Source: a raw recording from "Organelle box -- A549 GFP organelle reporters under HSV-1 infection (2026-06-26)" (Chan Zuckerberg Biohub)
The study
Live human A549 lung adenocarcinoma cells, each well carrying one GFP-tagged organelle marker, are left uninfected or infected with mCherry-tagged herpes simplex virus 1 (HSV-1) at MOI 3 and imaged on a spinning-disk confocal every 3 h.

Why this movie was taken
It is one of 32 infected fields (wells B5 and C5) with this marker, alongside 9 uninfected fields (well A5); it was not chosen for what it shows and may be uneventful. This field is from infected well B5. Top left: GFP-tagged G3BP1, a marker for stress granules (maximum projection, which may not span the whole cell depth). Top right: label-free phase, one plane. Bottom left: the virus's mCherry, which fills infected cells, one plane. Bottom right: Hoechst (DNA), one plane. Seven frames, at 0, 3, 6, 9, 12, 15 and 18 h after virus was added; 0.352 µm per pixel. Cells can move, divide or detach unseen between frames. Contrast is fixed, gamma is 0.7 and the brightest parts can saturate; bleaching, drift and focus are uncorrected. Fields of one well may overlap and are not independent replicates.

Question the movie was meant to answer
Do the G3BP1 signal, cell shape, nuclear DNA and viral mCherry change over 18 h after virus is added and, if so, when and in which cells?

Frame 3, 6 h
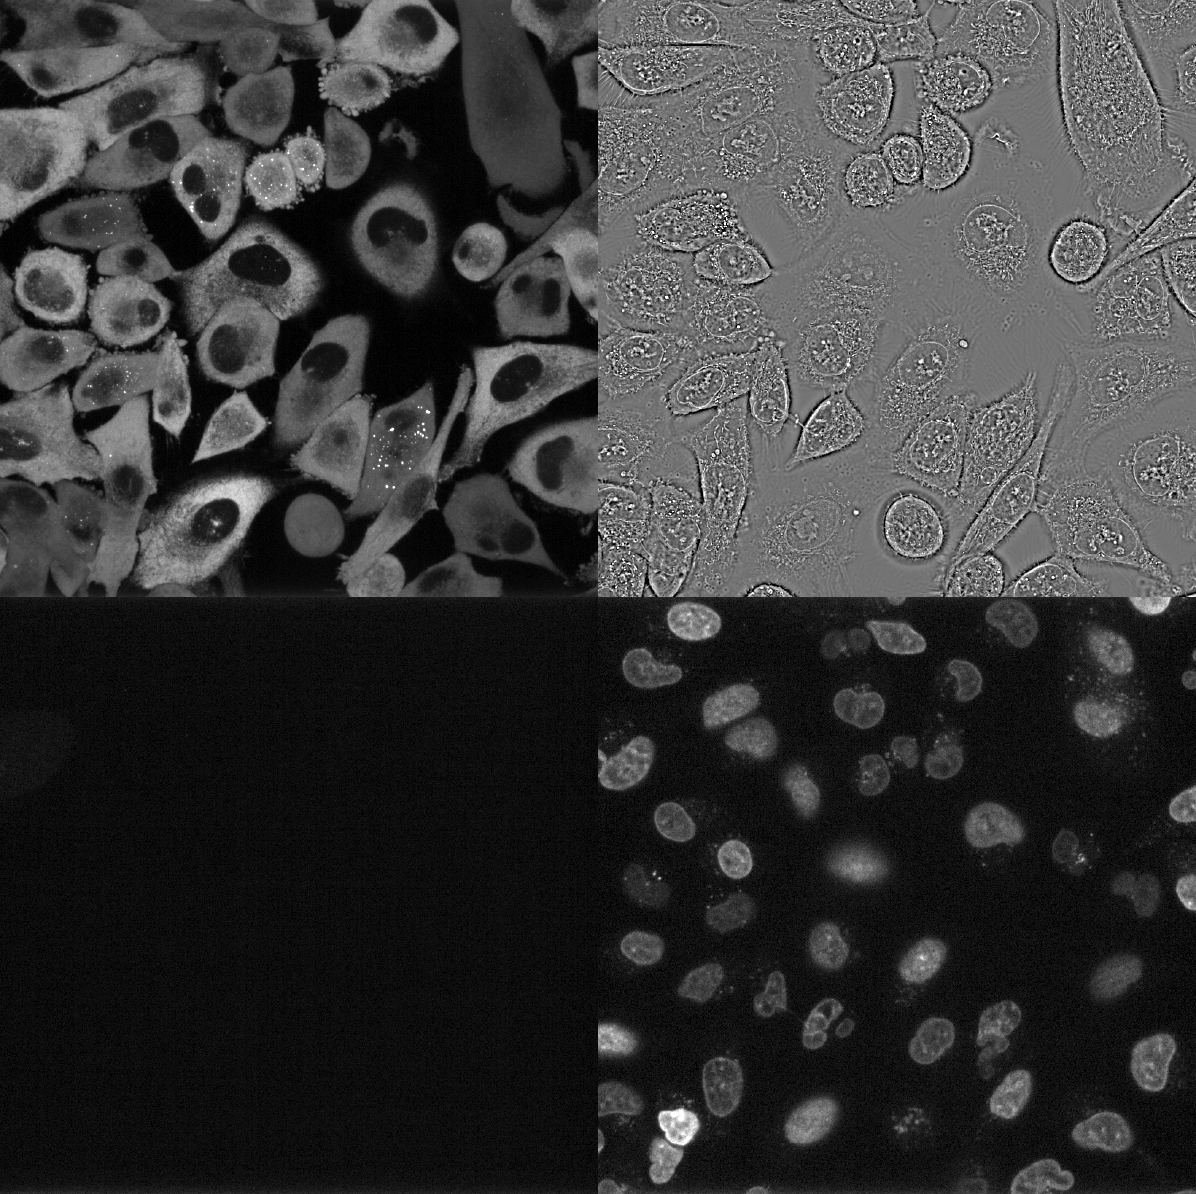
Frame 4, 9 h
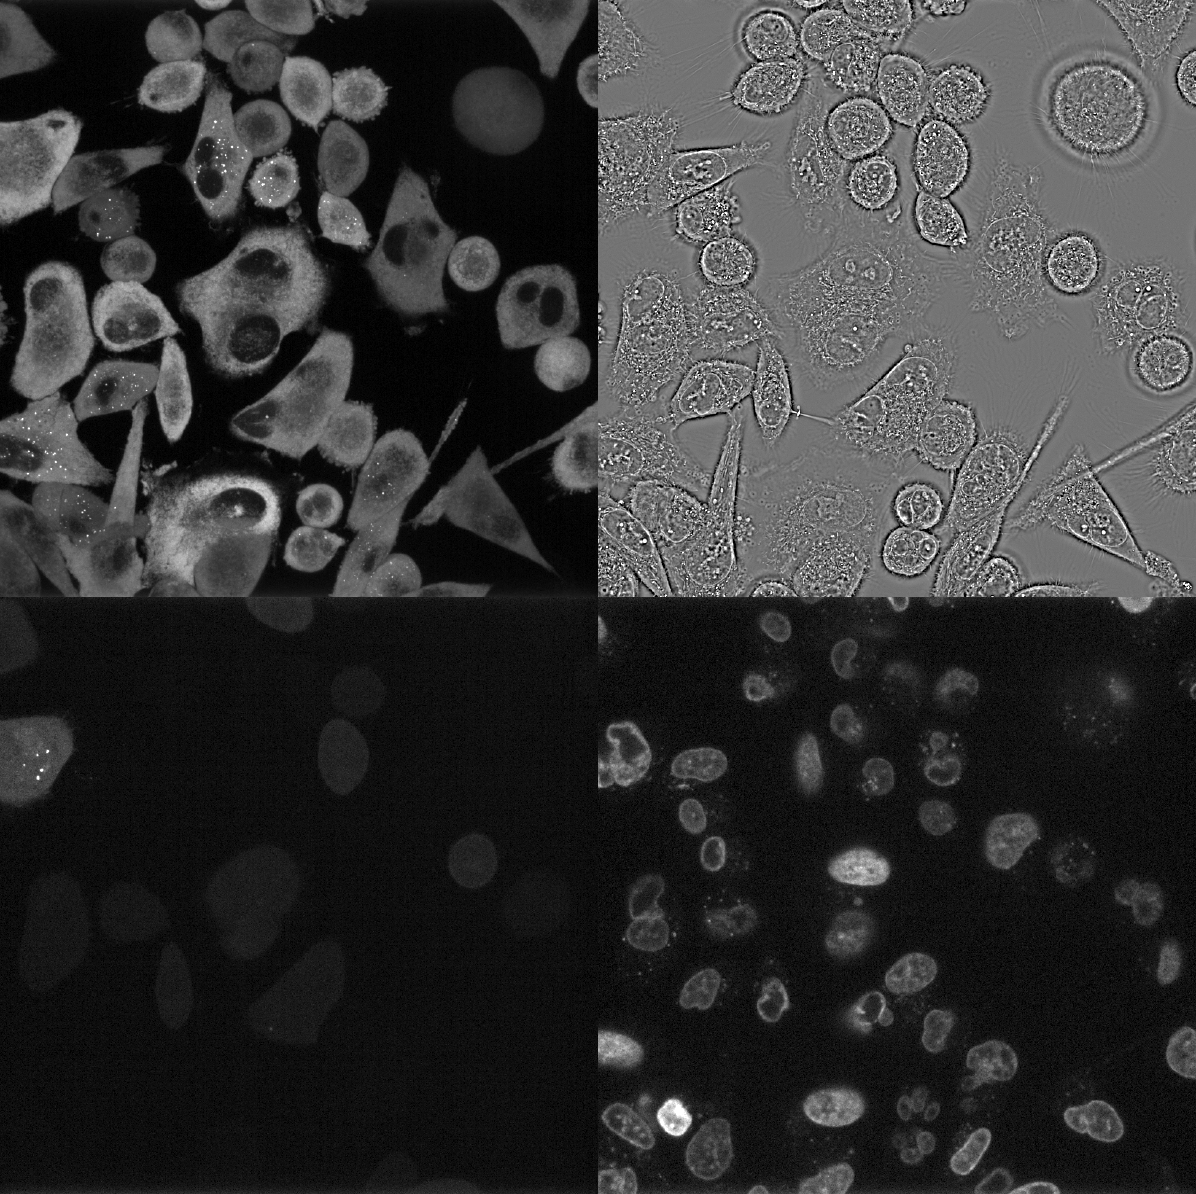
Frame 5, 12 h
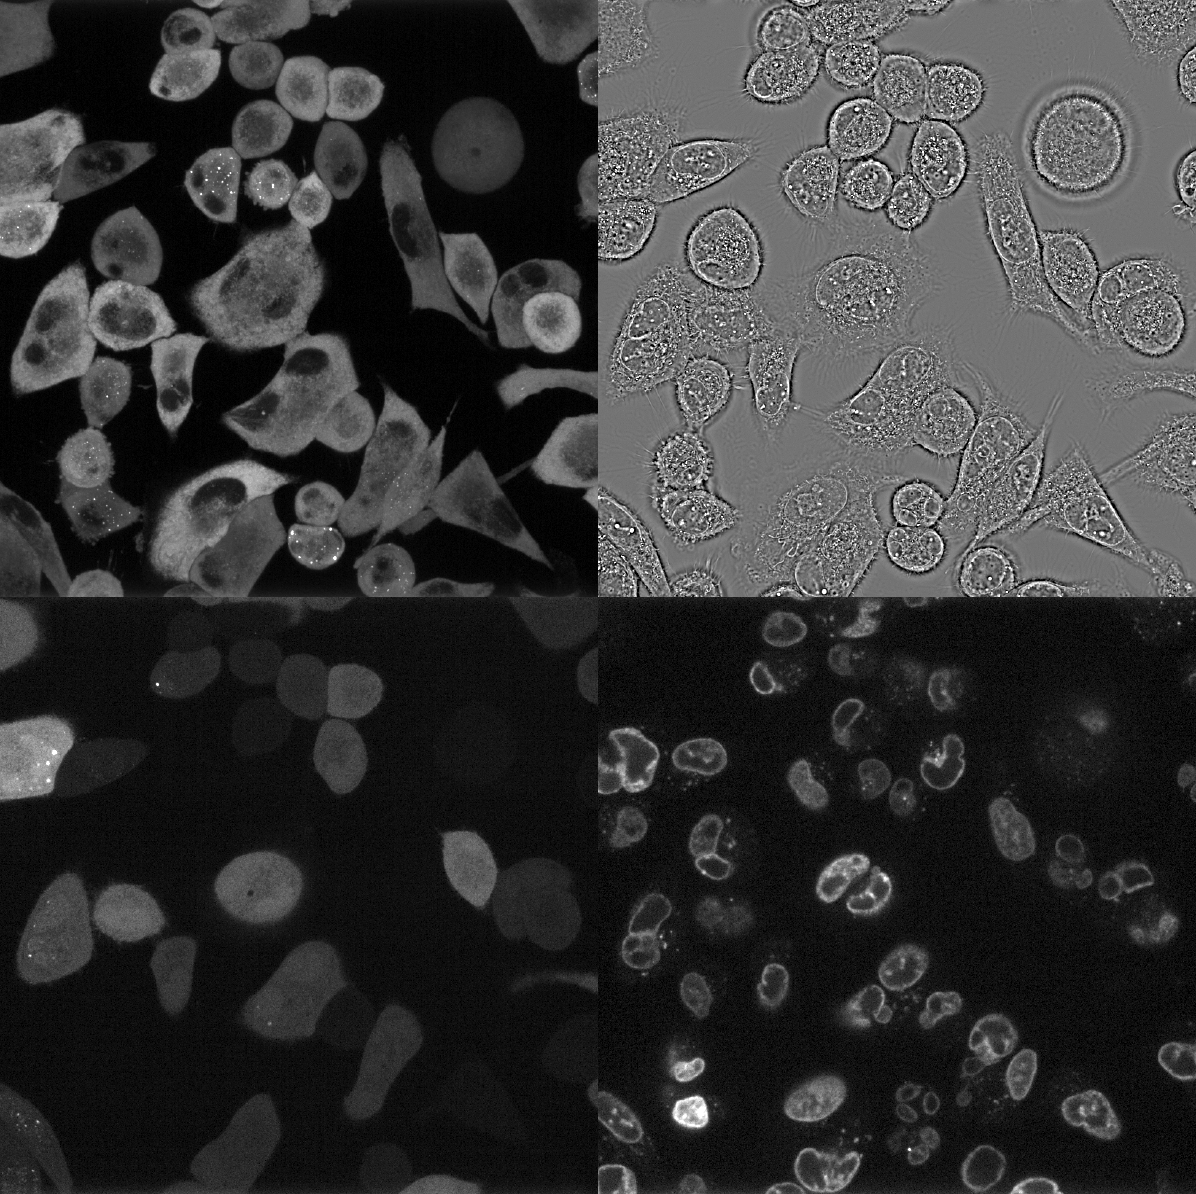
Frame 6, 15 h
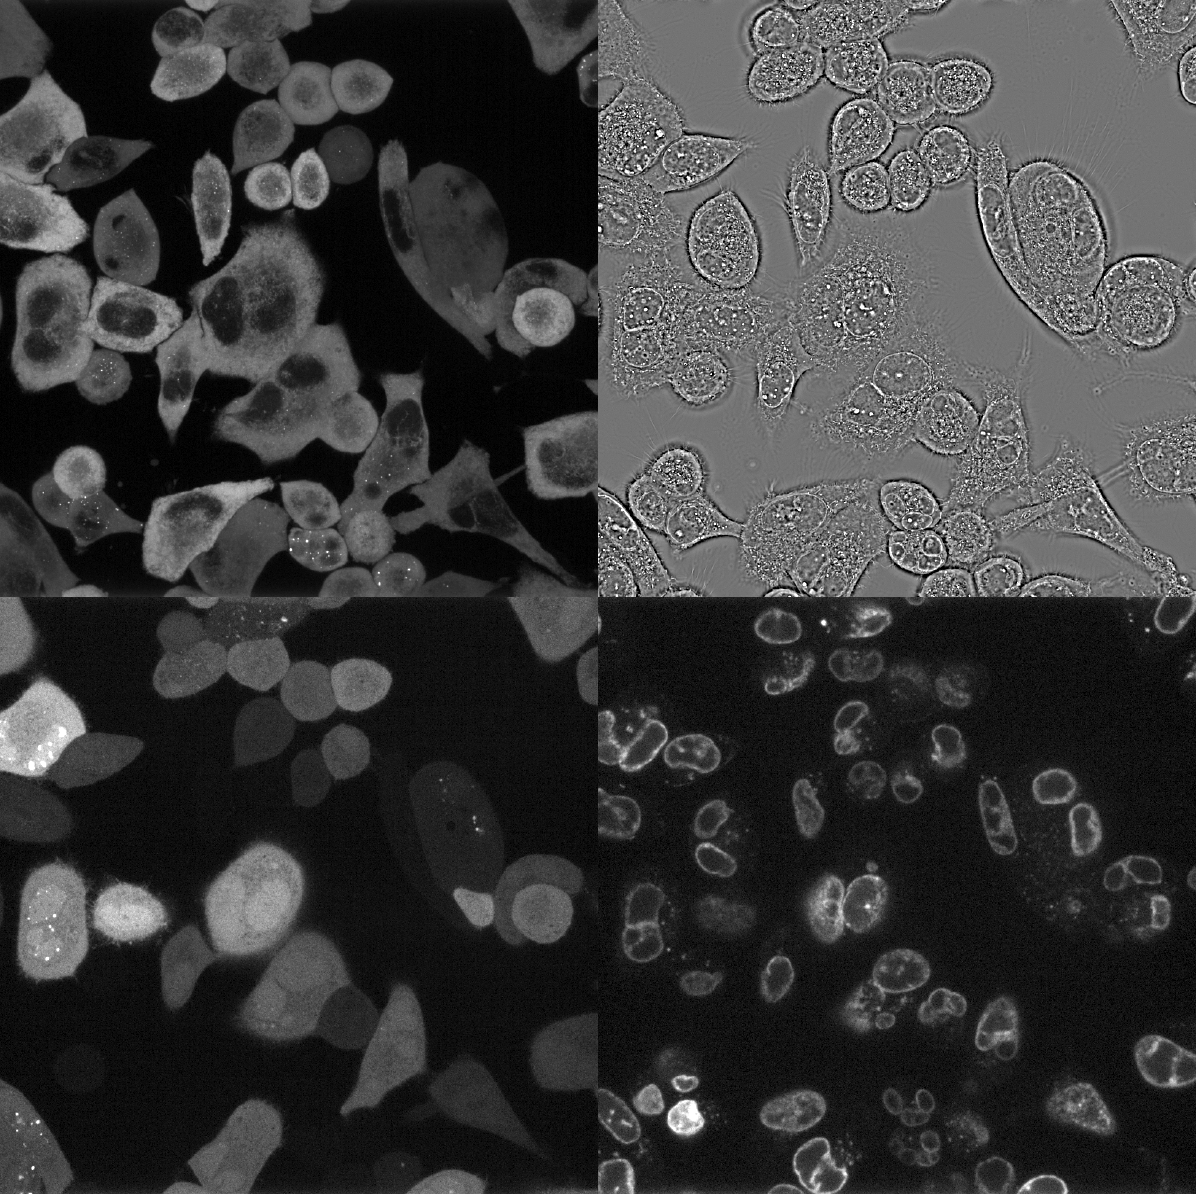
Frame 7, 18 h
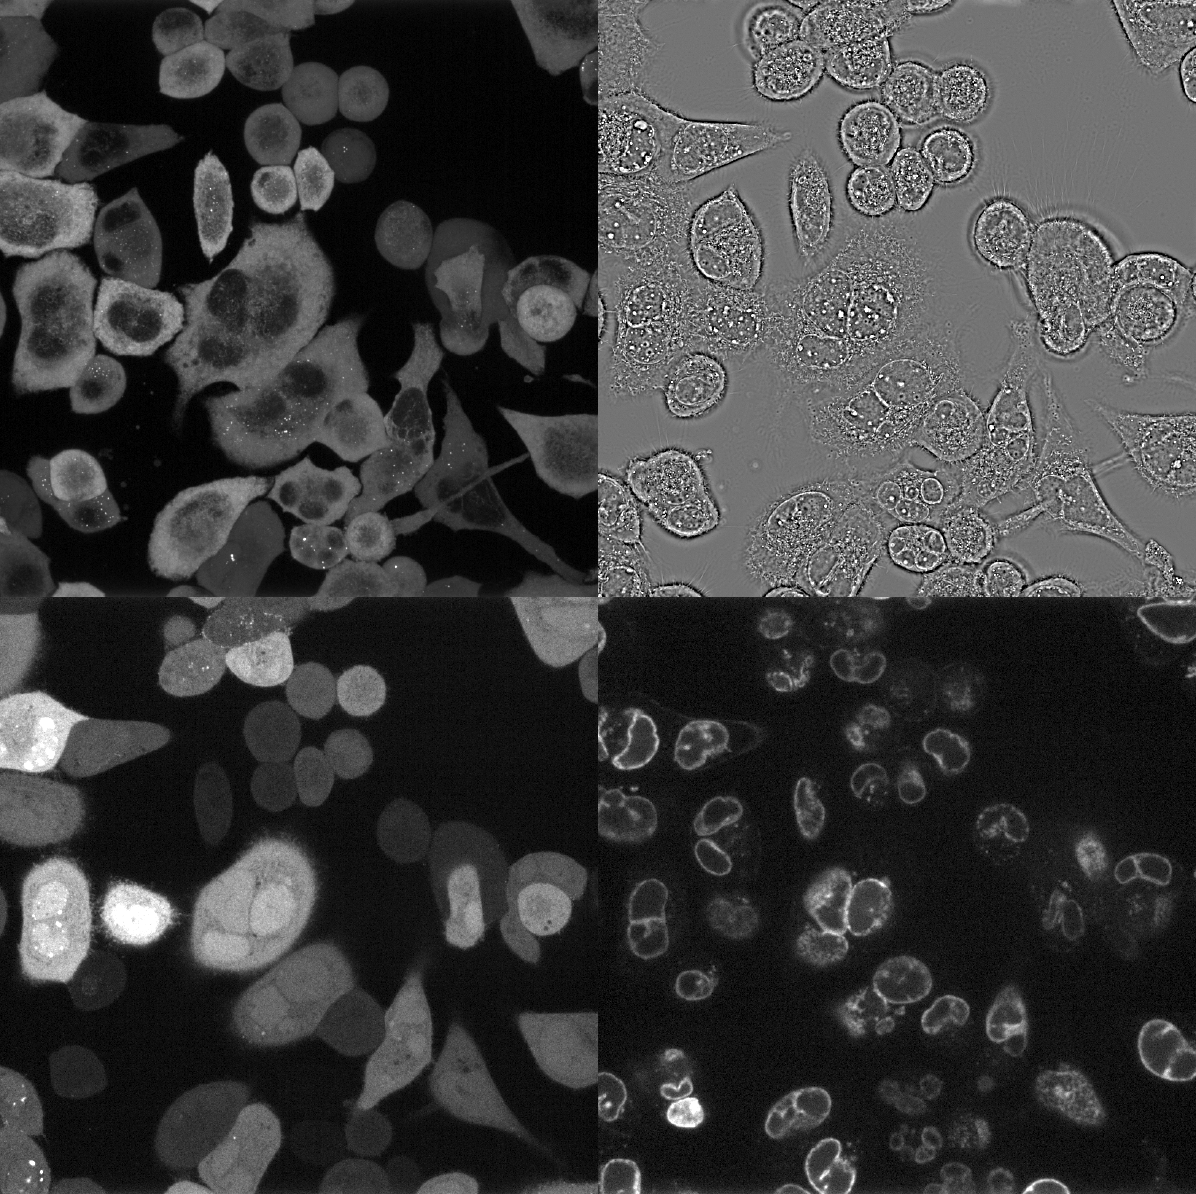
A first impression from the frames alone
G3BP1 granules form before detectable mCherry, and most granule cells become positive only late. Seen: at 6-9 h numerous foci occur mainly in mCherry-negative cells, while the first positive cells mostly keep G3BP1 diffuse. Most granule cells turn positive by 18 h, many after losing foci. Known: HSV-1 counters PKR and degrades mRNA, so wild-type infection often shows few granules. Inference: granules may mark a host translation arrest that delays the virus and is later overcome. Alternatively, stressed bystanders are infected later, or the arrest hides the reporter.

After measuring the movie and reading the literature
Cells with stress granules often show virus later
Twelve hours after herpes virus was added, 10 of 28 lung cells that had formed clumps of a stress-granule protein showed the virus's red marker, against 74 of 90 other cells, but the effect was uneven between fields and the movies cannot show whether the clumps cause the delay.

Tests of cause cannot be run here: there is no phospho-eIF2alpha, PKR or viral-genome measurement, no knockout, and 3 h sampling. Blinded retracking was not done. What follows is association.

In A549 cells given mCherry-tagged HSV-1, a minority of cells forms discrete cytoplasmic G3BP1 foci by 6-9 h. Clustered foci occur in four of four infected fields opened, from two wells, and in neither of two uninfected fields from 6 h on.

Cells with granules are more often still negative for the virus's mCherry. In hand-followed cells, 10 of 28 granule cells and 74 of 90 others are positive at 12 h; by 18 h, 17 of 22 and 76 of 80. The contrast is clear in three fields and indistinct in the fourth, where infection is faster. The stricter comparison uses only cells still negative at 9 h: 5 of 23 granule cells and 27 of 43 others turn positive by 12 h. The main field carries most of this (1/8 vs 12/17); B_5_15 shows nothing at 12 h (1/8 vs 2/9) and a gap only by 15 h (2/7 vs 8/9). One of three other cut-offs loses significance, and the 18 h difference is not significant. Automated segmentation supported the contrast only in well B5, at some times.

Foci had fallen below half their maximum at onset in 16 of 21 positive granule cells, but also in 3 of 5 that never turned positive. In C_5_6, two cells stayed granular while positive and one granular cell was bright red 3 h later. Granules therefore neither exclude viral expression nor reliably precede a long delay.

In three inspected granule cells nuclear DNA becomes rimmed only near mCherry onset, hinting that infection itself is late. A nuclear ratio did not confirm this, and one granule cell had rimmed nuclei without mCherry. I favour late or slow infection as a shared cause; bystander granules, active delay and a hidden reporter stay open.

Could processing produce it? GFP is a maximum projection, so thick, rounded or overlapping cells can collect foci and a neighbour's foci can be misassigned; controls are flatter and not thickness-matched. mCherry is one plane above a black point, so faint early signal may be missed. These could inflate the delay but do not readily make bright foci only in infected wells.

No paper accompanies the record. The nearest opened source reviews HSV-1 F and KOS as not accumulating stress granules, unlike vhs-defective virus; single-cell variability, transient PKR activation and bystander granules with another virus are known. What is left as new is the live association in these fields. A key vhs paper could not be opened, and this virus's genotype is unstated.

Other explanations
1. Granule-linked translation arrest actively delays the virus (about 12%). For: order of events in three fields. Against: in C_5_6, Ga has granules at 6 h and mCherry 39 at 9 h, and Gc and Gd stay granular while positive; B_5_15 GJ is granular and positive at 12 h; cells with no granules can also stay negative (main N24, B_5_15 n10). No perturbation.
2. Paracrine granules in uninfected bystanders that are infected later (about 20%). For: mCherry-negative, late nuclear change; known for feline calicivirus. Against: already present at 6 h; persistently negative N24 and n10 have hardly any foci. No infection marker independent of mCherry was conclusive.
3. Arrest hides only the reporter (about 8%). For: GC has rimmed nuclei without mCherry. Against: G1, G2, G4 nuclei change late.
4. Selection, tracking or imaging accounts for the delay (about 10%): unblinded tracks, eye-made labels, 5-9 granule cells per field, overlapping and fusing cells, single-plane mCherry with a display black point. This would not explain the granules' absence in controls.

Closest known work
Nearest opened: PMC4810271 (passages), review. Stress granules are not seen to accumulate after HSV-1 F or KOS infection, but form late with vhs-defective virus; loss of TIA-1/TIAR enhances HSV-1 growth. Left as new: a live single-cell association, in 4 fields of one experiment, between early G3BP1 foci and later reporter onset; no mechanism.
PMC6570482 (opened, passages): variable HSV-1 expression timing and antiviral activation in rare abortively infected cells; no stress-granule passage returned.
PMC12011305 (opened, passages): transient PKR activation with wild-type HSV-1; ADAR1 loss gives eIF2alpha arrest and less replication, also in A549. Not live granule tracking.
PMC8976915 (opened, passages): G3BP1 granules in bystanders of feline calicivirus infection.
PMC11083458 (opened, passages): ectopic vhs homologues and G3BP1 granules; cites granules in vhs-knockout HSV-1 infection.
PMC10374626 (opened): no match for stress granule or G3BP.
PMC6052315 (Burgess and Mohr 2018): not openable, the most relevant unread paper.

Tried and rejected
First detector (contrast only) flagged hundreds of foci in every field, controls included; discarded. Automated watershed cell tests were weak and mixed: main 12 h 0/3 vs 33/48 (p=0.039), B_5_15 9 h p=0.047, 12 h 3/9 vs 23/44 (p=0.47), 15 h p=0.014; C5 fields show no effect, e.g. 12 h C_5_15 2/2 vs 42/53 and C_5_6 2/2 vs 44/45. Hoechst core/rim ratio not significant. mCherry gain in the 3 h after onset was 14.0 in 12 granule cells vs 20.9 in 57 others, untested.
Granule labels were made by eye; several have few detected foci (C_5_6 Gf at most 2, main G7lo 3, B_5_15 GG 4, C_5_6 Gb 4; main G8 and B_5_15 GJ 2 at 9 h). Tracks G3, G7, N11, N12 and N22 are uncertain. Not run: blinded retracking, second annotator, matching for thickness or viral dose, the unopened fields.

